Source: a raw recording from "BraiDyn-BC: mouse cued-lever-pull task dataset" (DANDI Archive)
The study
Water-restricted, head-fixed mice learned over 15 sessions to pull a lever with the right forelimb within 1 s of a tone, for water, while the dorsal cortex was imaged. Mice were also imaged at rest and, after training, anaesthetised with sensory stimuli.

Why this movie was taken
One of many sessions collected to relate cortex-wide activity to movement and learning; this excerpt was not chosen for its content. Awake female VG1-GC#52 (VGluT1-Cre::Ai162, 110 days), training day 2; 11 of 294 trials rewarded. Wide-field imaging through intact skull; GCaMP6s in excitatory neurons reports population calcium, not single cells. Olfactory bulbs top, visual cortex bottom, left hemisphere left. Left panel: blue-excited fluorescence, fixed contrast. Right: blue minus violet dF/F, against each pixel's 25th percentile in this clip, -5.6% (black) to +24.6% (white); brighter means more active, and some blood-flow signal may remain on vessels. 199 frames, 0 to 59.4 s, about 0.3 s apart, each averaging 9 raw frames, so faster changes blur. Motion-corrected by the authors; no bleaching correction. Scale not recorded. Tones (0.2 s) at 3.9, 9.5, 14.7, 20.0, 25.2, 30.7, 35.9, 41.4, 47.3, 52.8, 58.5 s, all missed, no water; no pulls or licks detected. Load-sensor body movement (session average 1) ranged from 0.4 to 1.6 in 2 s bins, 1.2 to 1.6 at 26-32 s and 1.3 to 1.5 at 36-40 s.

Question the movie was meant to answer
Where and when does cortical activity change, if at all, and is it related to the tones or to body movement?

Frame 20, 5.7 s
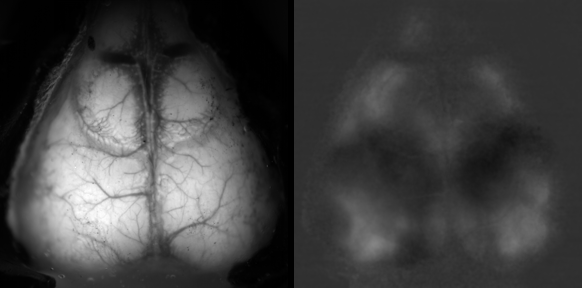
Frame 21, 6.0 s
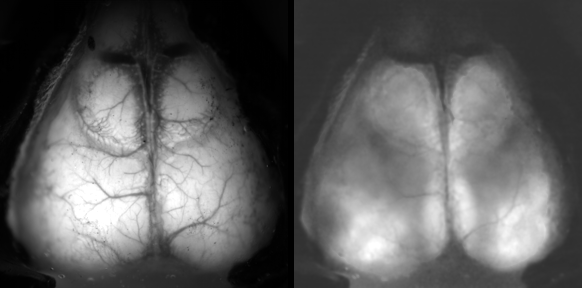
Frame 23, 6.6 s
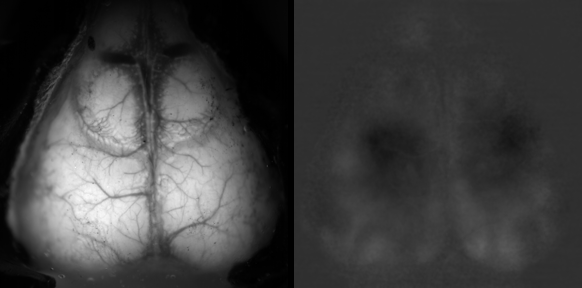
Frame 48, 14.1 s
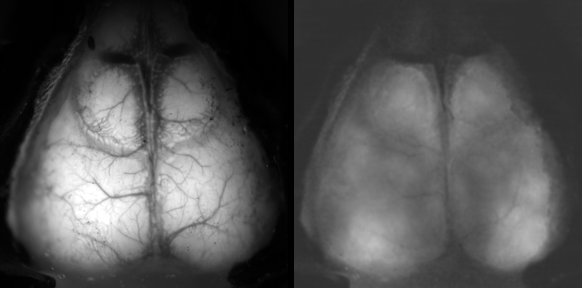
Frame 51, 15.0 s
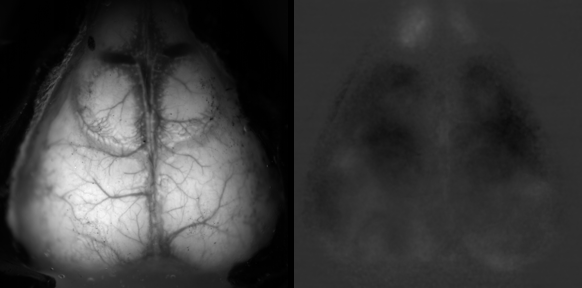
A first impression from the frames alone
Visual dip-then-surge often coincides with anterolateral or face-area activation, as if each were a blink or facial event. Seen: visual cortex falls below reference on both sides while anterolateral frontal and/or left lateral cortex is raised (4.8, 34.2, 57.6 s). It then surges on both sides at 6.0, 34.5 and 58.2 s. At 35.4 s the same frontal-high, visual-low pattern appears, but visual cortex then stays nearly flat. At 18.6 s the dip comes with medial rather than anterolateral frontal activity. The earlier notes list the dips and the frontal activity but do not test them as one composite event. Inference: an eyelid closure, whisk or facial movement could activate orofacial circuits, cut visual input on both sides and cause a surge on reopening. A purely intrinsic frontal-visual opposition with rebound is the main alternative. Body load sensors would miss facial events.

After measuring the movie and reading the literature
Visual dips are not tied to frontal-face activation
In one minute from one mouse, the visual cortex on both sides repeatedly dipped and then rose, but only 4 of 27 dips had the full frontal-high, dip-then-surge form and frontal or face activity was no higher at dips than at shifted times, so the pairing looks like chance overlap of ongoing activity; blinks themselves were never measured.

The deciding test could not be run: no eyelid, pupil or whisker trace was available, so whether any dip is a blink is untested. The test that could be run, whether frontal or face activity is more frequent at visual dips, came out against the reader's idea.

The example frames are real. At 34.2 and 57.6 s visual cortex on both sides was below reference, anterolateral frontal cortex was raised, and visual cortex then jumped. At 4.8 s the frontal rise had faded before the visual minimum. But of 27 dips in this minute only 4 had the full form, and frontal activity exceeded its own median at 13 of 27. Mean frontal activity at dips was 2.4% against 2.1% at shifted times (p=0.29), and face activity was low. No sampled frontal pixel was reliably raised, while 75% of sampled cortical pixels fell. Frontal activity neither led the dips nor predicted the surge.

Against this reading, anterolateral cortex was spared relative to other non-visual areas (p=0.006), though less clearly once clipped dips were removed (p=0.09). Small frontal rises at about a third of dips would usually be missed. A rare facial or blink event therefore remains possible.

The pairing is best read as overlap of ongoing activity, with vivid frames picked out. The fluctuations themselves are probably spontaneous. In 3 of 3 sessions of this mouse visual flicker was lower when the body moved, but not in 2 of 2 other awake mice, and another flicker measure in this clip showed no relation to movement. A drowsy state is thus only a guess.

Could processing have made it? Averaging 9 raw frames hides the order of fast events and can merge a frontal rise with a visual dip in one frame. The per-pixel 25th-percentile baseline makes 'below reference' relative to this clip. Display clipping shortens some dips and surges and affects relative sparing. Fixed regions were placed by eye. A one-minute excerpt gives few events. These could create or hide the apparent composite, but not the large bilateral signal, which is in raw blue fluorescence.

Bilateral spontaneous fluctuations are known in task mice (PMC6510533), as are slow-wave motifs; a dip then overshoot is known for human blinks. In the parts read the source paper does not report this, but its eye and face videos could decide it. I claim nothing beyond this clip for the dips; no new kind of event is left.

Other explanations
1. Blink, whisk or facial event as a common cause (the reader's idea): about 8% for the dips in general, about 15% for one or a few of the 4 full composites. For: sign matches human blinks; 57.6 s is striking; low power for small subsets. Against: no absolute AL or face excess, widespread fall, no AL lead, AL does not predict the surge. Excitation light was shielded from the eyes; ambient light unknown. 
2. Eye movement, eyelid change or light change without facial cortex activation: about 12%; not testable here. 
3. Intrinsic frontal-visual opposition with rebound: about 12%. For: relative AL sparing (p=0.006). Against: absolute AL-V1 correlation is positive (r 0.27), sparing weakens without clipped dips (p=0.09), no effect on surge size. 
4. Tone response: <5%. V1 p=0.16-0.89 from 0 to 0.9 s after tones; scattered AL p=0.01-0.03 before the tone and at 0.9 s are uncorrected. 
5. Blood flow or motion: <5%. Shifts <=0.1 px, but the shift correlates with V1 (r=0.68) and background with V1 (r=0.48), taken as brightness leakage because the sizes are tiny. Raw-corrected agreement does not by itself exclude blood flow; changes of 10-19% in one 0.3 s frame make it unlikely (inference). 
6. Aberrant events of GCaMP lines: about 5%; the paper's text reports none. Needs 30 Hz data.

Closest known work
Nearest: PMC6510533 (opened), widefield voltage/calcium imaging in task mice: ongoing fluctuations are largely bilateral. Same: bilateral spontaneous fluctuations. Differs: V1m less bilateral there (r=0.89 here), effect on visual responses independent of pupil-indexed arousal, no dip-surge composite in passages read. Nothing left as new beyond one more example, with visual dips that are large in this clip. 
PMC5401891 (opened): slow-wave motifs including visual-to-motor order, from anaesthesia towards waking; voltage imaging. 
PMC5328594 (opened): cortical motifs in awake and anaesthetised mice; mapped by spikes, no blink test seen. 
PMC5102580 (opened): measured human blinks give a dip then overshoot in early visual cortex; human, electrodes. 
PMC10466800 (opened): review of blink neurophysiology, mainly primate and human. 
PMC13738511 (opened, only abstract-length text): spontaneous cortex-wide rotation predicts mouse lever pulls; dataset not named. 
PMC10089924 (not opened, abstract): reduced arousal-driven activity and bi-hemispheric synchrony in mouse visual cortex.

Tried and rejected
AL minus whole-cortex mean (p=0.006) and global-regressed correlations (-0.44 to -0.68): rejected because the mean contains V1; medial frontal and face gave the same. Low-arousal account from movement: weakened by the two other mice. AL-conditioned surge size: null. Other AL region, pixelwise and lag tests: null for absolute rise. Regions placed by eye, not atlas. Not run because data are absent: eyelid, pupil, whisker alignment; 30 Hz order; full session; darkness.

